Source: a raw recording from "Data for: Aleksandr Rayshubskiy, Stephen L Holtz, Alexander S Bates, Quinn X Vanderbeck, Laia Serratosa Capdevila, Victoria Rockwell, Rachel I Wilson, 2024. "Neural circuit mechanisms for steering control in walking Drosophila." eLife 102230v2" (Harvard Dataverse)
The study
The authors investigate neural circuits for steering in walking Drosophila. This deposit holds 177 volumetric two-photon trials of the central complex, from four experimental and four control flies. Names suggest pump puffs (presumably ATP) meant to activate P-EN1 neurons through the channel P2X2 while E-PG compass neurons are imaged.

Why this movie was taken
It is one control trial, inferred to carry GCaMP6f in E-PG neurons (60D05) and P2X2 without a P-EN1 driver. The living fly is inferred to be tethered on a ball; walking is not shown. Top: green is channel 1 (inferred GCaMP6f), magenta the red detector (source unknown). Bottom: green dF/F of the same field, black-red-yellow-white for 0 to 3.1, relative to each pixel's 20th percentile. Neuropil, orientation and scale are not given. There are 250 frames, 0.2420 s each, over 60.5 s; each averages 3 volumes of 16 planes, so depths overlap. Images are smoothed, with contrast fixed within the movie and no motion correction, so brain movement can alter dF/F; mottling in dim recordings is mostly noise. Inferred puffs: 2.0, 7.7, 13.8, 20.1, 26.1, 32.0, 38.1, 44.2, 50.6, 57.2 s; substance, dose and site are unrecorded.

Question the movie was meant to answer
In a control fly, how does the green signal behave over time and across the field, and does it bear any relation to the logged pulses?

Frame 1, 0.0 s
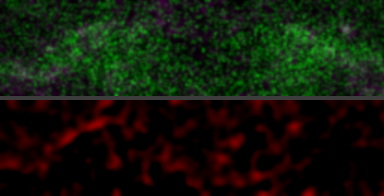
This fly's E-PG neurons, its compass cells, are inferred to carry GCaMP6f, which brightens as calcium rises during activity. In other work, each E-PG cell links a wedge of the ring-shaped ellipsoid body to a glomerulus of the protocerebral bridge, and the population's activity forms one bump that moves round the ring as the fly turns (PMC5440168). P-EN1 neurons combine this heading signal with turning signals and push the bump around. ATP should excite only cells that make P2X2: fly taste neurons have no ATP response of their own, and a P2X2 transgene without a driver gives them none (PMC7237442). P-EN1 should therefore stay unaffected, and the coming puffs test for leaky expression, pressure or movement effects against spontaneous E-PG activity.

Before the first puff, the E-PG population shows only weak fluorescence, in two broad regions flanking a dimmer middle. This is probably the ellipsoid-body ring round its central hole, cut off by the field edge; another control fly in this deposit shows such a ring more completely. The bridge remains possible, since the overlapping depths hide finer structure. The dF/F is low and mottled, mostly noise, so no convincing bump stands out. One thin streak is raised along the arched border of one flank; it could be modest calcium in E-PG processes, or a structural edge slightly displaced by brain movement. A single frame cannot separate these.

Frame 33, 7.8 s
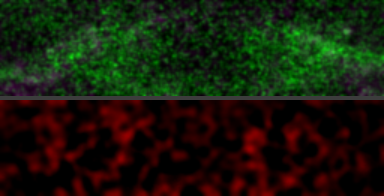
The E-PG population produces its first small rise along the field edge, and this begins before the first puff. Edge dF/F climbs from 1.5 s on both flanks and across the middle, then falls away beneath the arched border by 2.4 s. On the opposite flank it keeps growing to a peak near 0.9 at 3.4 s, returns to a low level by about 4 s, and lingers only patchily through 7.8 s. This could be a weak compass bump settling on the opposite side of the ring, mostly beyond the imaged edge; a single bump would explain why the arched-border side is then quiet. Slight brain movement or a focus shift could add to it, although the tissue barely moves sideways here.

The early start, about 0.5 s before the puff (2.0 s), argues against a simple puff response. The 3.4 s peak follows the puff by about 1.4 s, so a small added contribution cannot be excluded from one pulse.

The arched-border streak disappears and briefly returns in a shorter form, while the border itself sharpens and blurs, which favours displacement over sustained calcium. The second puff began only about 0.1 s ago, too recently to judge its effect.

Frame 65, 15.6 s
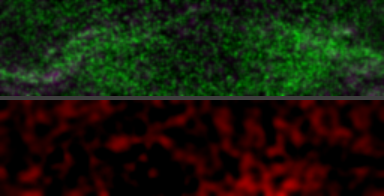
A subset of E-PG processes probably undergoes a local calcium rise lasting about 4 s, the clearest activity so far. On the flank opposite the arched border, at the field edge, dF/F is slightly up from 8.5 s and jumps to its strongest at 10.2 s, locally about 1.6, as the raw GCaMP6f signal brightens. It dips by 10.9 s, then returns above 1 in the same place from 11.2 to 12.2 s and spreads faintly into the interior of that flank. By 12.9 s a weaker rise lies nearer the middle, and soon after it has faded. A bump held on this side of the ring and then drifting along it could do this. The arched-border side shows only a faint rise near 10.4 s and is at noise level by 11.7 s, as expected if there is one bump. Tissue moving in across the field edge is less likely, because the landmarks hardly shift during these rises.

The strongest frame comes about 2.5 s after the second puff (7.7 s), although the rise starts less than 1 s after it and grows slowly. The third puff (13.8 s) brings nothing comparable: the spot is quiet 0.5 s later and only weakly raised at 15.6 s. The thin streak returning at 14.3 s coincides with a small tissue shift, so it is better read as displacement.

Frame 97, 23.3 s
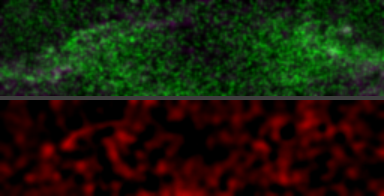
E-PG calcium rises twice along the field edge in this interval. At 18.2 to 18.7 s dF/F exceeds 1 in places on both sides of the dim middle and raw GCaMP6f brightens too; the rise is broad, nearly continuous, and centred near the middle, as if a bump sat on the part of the ring that joins the two flanks. Beneath the arched border it fades by about 19 s, while weaker signal lingers nearer the opposite flank. There it grows again from about 21 s, passes 1 locally at 21.4 s, and is back to weak patches by 23.3 s. A bump moving along the cut-off part of the ring and back to the opposite side would produce this sequence.

Movement explains 16.8 s: both upper borders light up as thin outlines, the tissue beneath darkens, and the landmarks jump together, then return by about 17.5 s. They stay in place through both calcium rises, so sideways displacement does not explain those, though a change in depth still could contribute.

The first rise comes about 4.4 s after the third puff, the second only about 1.3 s after the fourth (20.1 s). With an earlier rise near 2.5 s after the second puff, the delays differ widely, which argues against a fixed response even though the fourth puff alone could be read as one.

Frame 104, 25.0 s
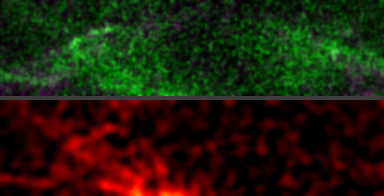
The E-PG bump probably crosses from the opposite flank to the arched-border flank, passing along the field edge. Calcium rises on the opposite edge at 24.0 to 24.3 s, its strongest point moves toward the middle at 24.5 s, and a faint rise appears on the arched-border side at 24.8 s. By 25.0 s that side jumps above 1, with raw GCaMP6f brighter too, while the opposite flank drops close to its lowest level so far. One side falling as the other rises within about 0.7 s is what a single bump rotating round the ellipsoid body would do, with inhibition silencing the wedges it has left.

The arched border and a strand beside it also sharpen. The landmarks hold their positions, so sideways displacement is unlikely; a small depth change, or calcium in E-PG fibres along the border, could account for it.

The crossing comes 4 to 5 s after the fourth puff, against about 2.5, 4.4 and 1.3 s for the main rises after the second, third and fourth puffs. Such scatter suits activity of the fly's own, perhaps following a turn, better than a pulse response; walking is not shown, so the turn is a guess.

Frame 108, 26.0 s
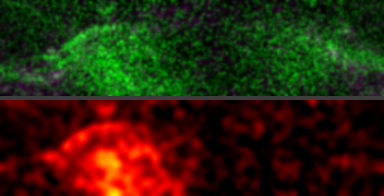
E-PG processes beneath the arched border probably undergo the largest calcium rise so far, after roughly a second of sustained activity at the field edge. From 25.0 to 25.8 s, dF/F stays high there while the arched border brightens separately. By 26.0 s the signal fills much of the flank, with dF/F around 1.5 or more at its core, and raw GCaMP6f brightens throughout it; mean interior calcium nearly doubles in that one 0.24 s step. Activity moving inward along the ring, recruiting neighbouring E-PG wedges, could do this, and GCaMP6f is fast enough to report it.

Sideways movement adds little, because the landmarks stay where they were. The border brightens in the GCaMP6f signal but not in the red detector, so it may be calcium in E-PG fibres running there, although a slight depth change is not excluded. The opposite flank stays near its lowest level, as expected if the bump is now wholly on this side.

The episode clearly began before the fifth puff (26.1 s), and the last frame barely reaches it, so that puff cannot explain the onset. The last puff before it was nearly 5 s before the flank lit up, so neither pulse accounts well for this episode.

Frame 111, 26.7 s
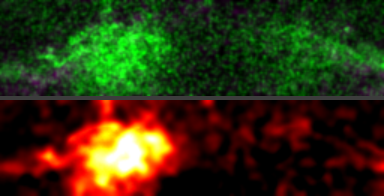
E-PG processes beneath the arched border probably undergo a still stronger calcium rise. Between 26.0 and 26.2 s the dF/F core climbs to about 2 to 2.5, holds there at 26.5 s, then jumps by 26.7 s to the top of the scale, near 3, as raw GCaMP6f forms a dense, bright patch. The strongest activity also shifts away from the field edge and toward the dim middle, while the edge itself weakens, as if the bump were moving round the ring into neighbouring wedges. A thin strand rising from the patch has brightened since 26.0 s, and a second one nearer the middle brightens by 26.7 s, which suggests that fibres of successive E-PG groups become active in turn.

A change in depth may exaggerate the last step: the tissue twitches slightly at 26.5 s, and the opposite landmark blurs at 26.7 s. So large a one-sided brightening is hard to explain by movement alone. The opposite flank stays near its minimum, in keeping with a single bump and strong inhibition elsewhere.

The jump comes about 0.6 s after the fifth puff. That puff cannot have started the episode, but it could have amplified it, directly or through pressure; no earlier puff had a comparable prompt effect, so coincidence is plausible.

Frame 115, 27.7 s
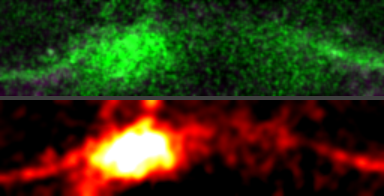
A compact group of E-PG processes stays strongly active for about a second. The core passes the top of the dF/F scale and remains there from 27.0 through 27.7 s, as raw GCaMP6f stays bright, so further growth or decline is hidden. In larval fly terminals GCaMP6f halves in about 0.4 s (PMC4846379), so this suggests continued firing; recurrent excitation could sustain it, with inhibition keeping it local. The patch moves slightly further toward the dim middle as its trailing flank and the field edge fade, like a slowly shifting bump.

The patch's own fibres probably light up with it. The strand rising nearest the middle overtakes the first one, matching the patch's shift. Thin strands also brighten along the lateral border on both sides, without matching brightening in the red detector and without sideways movement of the tissue, so calcium in E-PG axons explains them better than displacement. In another control fly of this deposit, paired lateral strands brighten in the same way with one active arc of the ring. E-PG cells of both brain sides meet in each part of the ring, which could carry the signal out to both sides, probably toward the galls.

The opposite flank itself gains only faint signal, so this is one bump. Its activity outlasts the fifth puff's onset by 1.6 s but, having begun earlier, does not establish a puff response.

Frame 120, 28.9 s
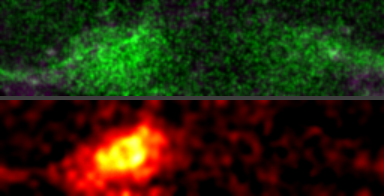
The same E-PG processes now probably fire less, and their calcium declines largely in place. Their dF/F core stays beyond the top of the scale through 28.4 s, shrinking as it does, and falls to about 2 to 2.5 by 28.9 s, while raw GCaMP6f dims as well. Averaged over the flank, the loss is only about a third in 0.7 s, slower than the indicator's half-decay of about 0.4 s in larval fly terminals (PMC4846379), so firing probably tapers off rather than stopping abruptly.

At 27.9 s a faint band extends from the patch across the dim middle to the opposite border, where the thin lateral strand is at its brightest. Both then fade together, which fits fibres of the same active E-PG cells crossing the ring better than a second bump. The patch retreats from the middle while weak signal persists toward the field edge, so the earlier drift toward the middle has reversed. No opposite group takes over.

The landmarks stay in place, so sideways movement does not explain the decline; some change of depth could still exaggerate it. By 2.8 s after the fifth puff, this timing shows no clear puff effect.

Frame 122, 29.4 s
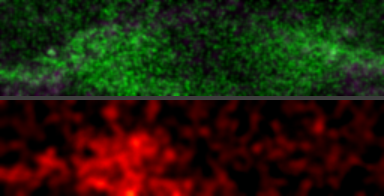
The bump beneath the arched border leaves the interior and retreats toward the field edge. Much of the core falls from a dF/F of about 2 to 2.5 at 28.9 s to nearer 1 to 1.5 by 29.2 s, leaving only a thin, brighter strip, and by 29.4 s it is mostly below 1 as raw GCaMP6f dims too. The interior loses about a third of its signal per 0.24 s step, a half-time near 0.4 s, which is about as fast as GCaMP6f itself decays in larval fly terminals (PMC4846379). Firing in the interior has therefore probably dropped close to zero.

The edge behaves differently: its dF/F stays level near 0.6 while the interior empties, so residual decaying calcium alone does not explain it. E-PG processes at the edge, where the episode began, are probably still active, as if the bump were moving back round the ring and out of the imaged field. The opposite flank stays quiet. A small landmark beside the border sharpens at 29.4 s, so a slight focus change may contribute. The decline comes about 3 s after the fifth puff and before the sixth, so neither puff's onset marks it.

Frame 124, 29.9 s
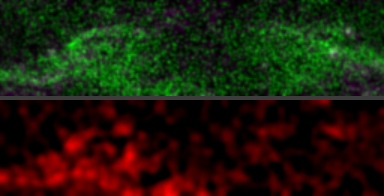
The E-PG group beneath the arched border finishes its episode, leaving weak calcium that no longer forms a compact bump. By 29.6 s dF/F across the former core falls to roughly 0.5 to 0.7, as expected if little firing remains and GCaMP6f is still decaying.

By 29.9 s the signal is patchier, with spots back near 1 along the field edge toward the dim middle and on the flank beside the border. Residual calcium alone cannot rise, so a few E-PG processes may still fire weakly at the edge, where raw GCaMP6f is slightly brighter. The flank spot is better explained by movement: it coincides with the border, which has sharpened as a second landmark reappears on the opposite side, suggesting a small depth shift.

The opposite region shows only scattered noise-level signal, so no successor bump appears there. The fifth puff began 3.8 s ago and the sixth is about 2 s away, so this quieting follows no new pulse.

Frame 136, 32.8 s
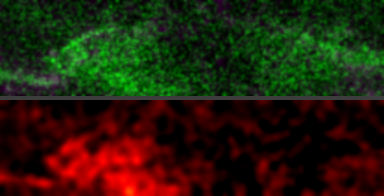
E-PG processes beneath the arched border probably become active again, after about 1.5 s in which most of the interior stayed quiet. Calcium never settled at the field edge: dF/F there stays well above its early baseline, and from 30.4 to 30.9 s it is strongest nearer the dim middle, as if the bump lay mostly beyond the edge. It then climbs above about 1 by 31.8 s and is strongest close to the middle at 32.3 s, with raw GCaMP6f brighter along that strip. By 32.6 to 32.8 s the peak is back beneath the arched border and a broad rise near 1 fills the flank, repeating the edge-first order seen before the large episode. A bump swinging out of the field and back in along the ring would do this. The opposite flank stays weak.

The opposite landmarks blur as the arched border thins in the last step, so a change of depth may contribute, but the tissue does not shift sideways.

The renewed rise slightly precedes the sixth puff (32.0 s), so that puff cannot have started it, though it could have added to the spread. On this side of the ring it comes about 7 s after the previous rise began, but opposite-side rises fell at shorter and less even intervals, so a regular rhythm is not established.

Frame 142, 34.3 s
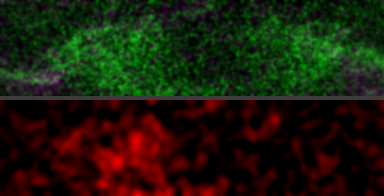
The renewed E-PG activity beneath the arched border moves off the field edge and into the interior of the flank, without yet forming a compact patch. Calcium at the edge is strongest at 33.0 to 33.2 s, with dF/F near 1.5 in small spots, and then falls by half by 34.3 s. The interior falls much less over the same time, holding patches of roughly 0.5 to 1, so firing probably continues there and this is not simply indicator decay.

The remaining signal lies slightly nearer the dim middle, as in the large episode, because the flank by the border fades first. A bump shifting along the ring among neighbouring E-PG wedges would do this. The border sharpens at 33.5 s with its own bright spot, which may be displacement or a depth change, but the landmarks hold still until about 34.3 s, so movement explains the inward shift poorly. The opposite flank stays at noise level.

By 2.3 s after the sixth puff, nothing resembles the jump after the fifth, making coincidence more likely there.

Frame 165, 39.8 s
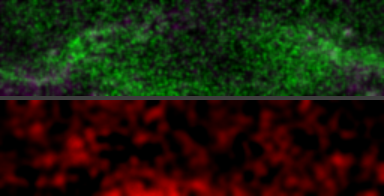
E-PG processes beneath the arched border gather into one compact active group, completing the inward shift from the edge. From 34.6 s their calcium condenses, and by 35.2 s it forms a compact patch with a dF/F core near 1.5 to 2 and brighter raw GCaMP6f, in roughly the territory of the earlier large episode. It falls to about 1 or less by 36.2 s and is largely gone by 36.9 s. Edge activity thus came before a compact patch again, by about 3 s, though this one is weaker and briefer. The opposite landmark is sharp at 35.2 s but also at 37.9 s, when no patch appears, so a focus change alone is unlikely. The opposite flank stays quiet, as a single bump predicts.

The patch forms about 3 s after the sixth puff, unlike the earlier surge near the fifth, which favours spontaneous activity. Weak edge signal returns from about 36.5 s. Around the seventh puff (38.1 s) the tissue briefly shifts and both borders light up as thin outlines; the shift is already under way at 37.9 s, so brain movement, not calcium, explains those outlines, and a puff need not have caused it. By 39.8 s the field edge rises again to about 1, 1.7 s after that puff.

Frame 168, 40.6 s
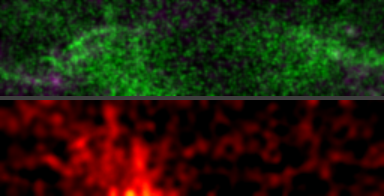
E-PG processes at the field edge beneath the arched border are probably firing more strongly, and activity is beginning to reach their neighbours: the edge-first order seen before. Edge dF/F climbs from about 1 at 39.8 s to roughly 1.5 or more by 40.3 s, as a weak rise spreads through the flank and raw GCaMP6f brightens. By 40.6 s small edge spots approach 2, and a narrow column just above 1 extends inward on the side nearer the dim middle. No compact patch has formed, and the opposite flank stays near noise.

The first of the thin strands seen in the large episode rises above the border again, so it is probably active E-PG neurites. The streaks along the outer border may be partly displacement, since that border sharpens and the tissue shifts slightly sideways at 40.6 s.

This rise strengthens about 2 s after the seventh puff. Earlier rises peaked anywhere from about 1 to 5 s after a puff or began before one, so this adds no fixed delay. It comes roughly 8 s after the last strong edge rise, so any rhythm is loose, and pulse locking remains unsupported.

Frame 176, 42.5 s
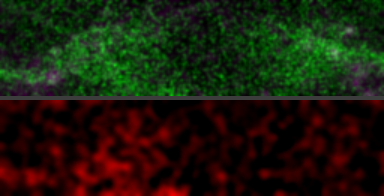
E-PG activity beneath the arched border spreads a little further inward, then subsides without gathering into a compact patch. At 40.8 s calcium along the field edge broadens inward at a dF/F of roughly 1 to 1.7, with raw GCaMP6f brighter there, and the interior reaches its highest mean at 41.1 s as the edge is already falling. By 41.3 s little exceeds about 1. A patch near 0.8 to 1 lingers inside the flank at 41.5 s, and by 42.3 s little stands above the mottling. The decline takes over a second, only somewhat slower than GCaMP6f's half-decay of about 0.4 s in larval fly terminals (PMC4846379), so firing probably falls off quickly after the peak. Recruitment may have fallen short of what recurrent excitation needs to sustain a bump, or the bump may have turned back out of the field.

Blurring of the opposite landmark at 41.5 s suggests a depth shift, but the landmark is sharp again by 42.3 s while calcium stays low, so focus alone does not explain the loss. At 42.5 s a small rise near 1 returns at the edge toward the dim middle, too brief to interpret. The opposite flank stays quiet, and no new pulse coincides with the decline, 3 to 4 s after the seventh puff.

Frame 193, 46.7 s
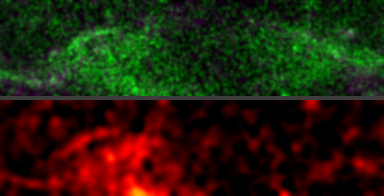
E-PG processes beneath the arched border probably fire together again after a lull of about 2.5 s. The small edge rise at 42.5 s came to nothing: by 43.2 s calcium is near baseline, and it stays low through 45.2 s. Activity then returns edge-first, with edge dF/F near 1 at 45.9 s. By 46.7 s an edge spot approaches 2, a broad rise of about 1 to 1.3 fills the flank, and raw GCaMP6f brightens in both places. This fits a bump moving in along the ring, or neighbours recruiting one another, though no compact patch has formed.

The curved streak follows the sharpened border, landmarks on both sides soften, and the tissue shifts slightly, so movement or a depth shift probably adds to the rise. The opposite flank has only small spots.

The eighth puff (44.2 s) evokes nothing at 0.5 or 1.0 s, arguing against prompt excitation. The rise at about 2 to 2.5 s resembles that after the seventh puff, but other delays varied, and spontaneous rises 6 to 9 s apart would often overlap puffs spaced about 6 s apart.

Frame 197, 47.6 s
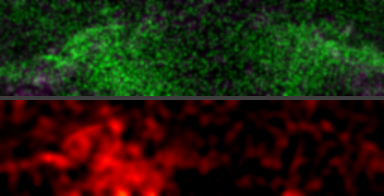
The E-PG processes beneath the arched border recruit one another into a broad, short-lived patch, which then loosens from about 47.1 s. At 46.9 s the edge activity widens and a band joins it from inside the flank. By 47.1 s calcium fills much of the interior and is also at its highest along the edge, with dF/F about 1.3 to 1.6 and raw GCaMP6f brighter across it. At 47.4 s a small edge spot reaches about 2, but the edge as a whole and the interior have both begun to fall, and they go on falling together through 47.6 s. The activity therefore weakens in place; one bright spot is too little to show a bump sliding out of the field.

The first thin strand above the border is raised again, as in the large episode, so E-PG neurites probably share the activity. Movement may contribute too: the opposite landmark, sharp at 46.9 s, blurs by 47.4 s, and the streaks at 47.6 s follow the border and its outer flank. The opposite flank stays near noise. This fullest spread comes about 3 s after the eighth puff, close to the compact patch after the sixth, but other pulses lacked such a match, so locking remains unsupported.

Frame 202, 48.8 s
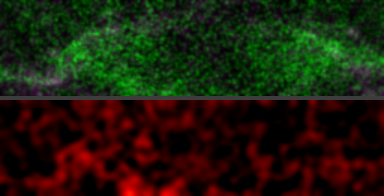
The E-PG processes inside the flank beneath the arched border wind down over about a second, while those at the field edge keep firing weakly. Interior calcium still holds a small spot near a dF/F of 1.5 at 47.9 s, spreads thinly at about 0.8 to 1 by 48.1 s, and breaks into patches near the mottling by 48.8 s. Because the interior barely falls between 47.6 and 48.1 s, indicator decay alone does not fit, and firing probably tapers.

The edge briefly brightens again at 48.1 s, to about 1.3 to 1.7, and still holds two spots just above 1 at 48.8 s. Activity thus both begins and outlasts the interior rise there, which suggests that the main active group lies at or beyond the imaged edge, on the part of the ring outside the field; tissue shifting across that edge could also make it flicker. The weak flank signal at 48.8 s follows the border while the tissue is slightly displaced, so displacement probably explains it.

The opposite flank stays quiet. The decline, 3.4 to 4.6 s after the eighth puff, coincides with no new pulse.

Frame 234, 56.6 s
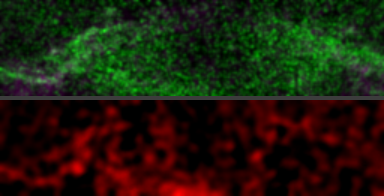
The E-PG processes at the field edge go quiet for several seconds, apart from one flicker, then fire strongly again. The weak edge activity lingers at 50.1 s; one small group of spots reaches about 1 in a single frame at 51.0 s and is gone in the next, and the edge is lost in the mottling at 52.7 and 53.9 s. From about 54.9 s calcium climbs broadly along the edge beneath the arched border and holds a plateau from 55.4 to 56.4 s, with dF/F spots of about 1.4 to 2 and brighter raw GCaMP6f. At 56.6 s the edge is nearer 1 and strongest closer to the dim middle, as if a weakening bump had shifted there. No compact interior patch is evident, and the opposite flank stays weak.

The outer border sharpens into a streak as the opposite landmark softens, so a depth change could mimic some of the rise and shift; the sideways position of the tissue hardly changes.

The flicker falls about 0.4 s after the ninth puff (50.6 s), but at one frame it is no stronger than other isolated spots, and no sustained rise follows at 0.9, 2.1 or 3.3 s. The tenth puff has not begun. The plateau comes 4.8 s after the ninth puff, against 2 to 3 s after the previous two, so no fixed delay appears; it follows the last edge peak by about 8.5 s.

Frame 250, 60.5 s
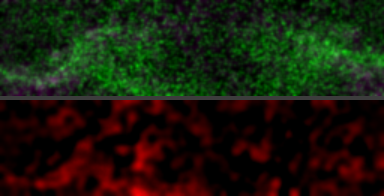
The E-PG processes at the field edge probably wind down through the tenth puff, and the trial ends just as weak activity may be returning. Edge calcium falls from a dF/F near 1 at 56.6 s to patches by 57.8 s, one small spot at 58.6 s and near the mottling by 59.1 to 59.8 s. The puff at 57.2 s therefore evokes no visible rise 0.6, 1.4 or 2.1 s later, again as expected if no cells carry functional P2X2.

In the last two frames, from 60.3 s, spots just under 1 reappear at the edge and, at 60.5 s, inside the flank beneath the arched border, with slightly brighter raw GCaMP6f. This could be early recruitment, but two frames are too few, and the tissue shifts noticeably in the last one.

Across the trial, E-PG activity lies first on the opposite flank and the middle of the edge, then crosses at 24 to 25 s to the arched-border flank and stays there. One flank is quiet while the other is active, and rises follow puffs at inconsistent lags. A single spontaneous compass bump, moving partly in and out of the imaged ring, explains this better than a pulse response, although this single trial cannot exclude a weak or indirect effect.

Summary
E-PG neurons carry the fly's heading signal, and GCaMP6f (inferred) reports their calcium. In other work, their activity forms one bump that moves round the ring of the ellipsoid body (PMC5440168), which this field probably shows cut off at one edge. The population starts near baseline (0.0 s). Calcium then rises at the field edge, mostly on the flank opposite the arched border (3.4 s, strongest at 10.2 s, 11.2–12.2 s, 21.4 s), and once along the whole edge (18.2–18.7 s). At 24.3–25.0 s activity crosses along the edge to the arched-border flank as the opposite flank falls silent. The largest episode spreads inward there by 26.0 s, passes the top of the dF/F scale from about 26.7 to 28.4 s, then empties from the interior by 29.6 s while the edge stays active. Weaker episodes follow on the same side near 32–33, 35.2, 40.3–41.1, 46.7–47.4 and 55.4–56.4 s, and spots return at 60.3–60.5 s. This suits a single bump moving partly in and out of the imaged ring. Brain movement is small and explains some thin outlines (16.8, 37.9–38.4 s), not the main rises.

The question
The movie answers partly. The E-PG signal changes in local episodes, on one flank and then the other, not as a field-wide response. It shows no consistent relation to the pulses: the main rises peak about 1.4, 2.5, 4.4 and 1.3 s after puffs one to four, begin before the fifth and sixth, and come about 2–5 s after puffs seven to nine. The first rise also began before its puff. Averaged over the ten pulses, no region rises beyond what shifted pulse times give. The frame at 26.0 s is most telling, because the largest episode is already under way before the fifth puff (26.1 s), although that puff could have amplified it. By contrast, in one trial of an experimental fly the first two of four puffs drove one flank of the ring from near baseline to about 1.7 or more within 0.7 s; the third found it already rising and the fourth had little prompt effect. Ten pulses, unrecorded delivery and uncorrected depth changes leave a weak or indirect effect possible.

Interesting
1. Edge-first entry: most episodes beneath the arched border start at the field edge before the interior brightens (25.0–26.0 s, 32–35 s), and some subside without forming a compact patch (40.8–42.5 s). The bump may enter from the part of the ring outside the field, or recurrent recruitment may need a threshold. Confidence is moderate for the order, low for the cause. A field holding the whole ring, then silencing E-PG output, would test this.

2. Loose recurrence: on the arched-border side, strong rises return every 6–9 s, but rises on the opposite side were less evenly spaced. This could be heading changes from walking, an intrinsic rhythm, or chance. Confidence is low, since puffs have a similar spacing. Trials without puffs or with randomised intervals, plus ball tracking, would separate these.

3. One bump and its fibres: activity on one flank leaves the other quiet, and during the large episode thin strands brighten above the patch and along the lateral border on both sides (27.0–28.2 s) without tissue shift. A control fly without logged puffs in this deposit shows the same pairing of a ring patch with lateral strands. They are probably E-PG axons leaving the ellipsoid body, perhaps for the galls. Confidence is moderate for a single bump in the ring, low for the strands' targets. Examining individual planes against an anatomical stack would decide.

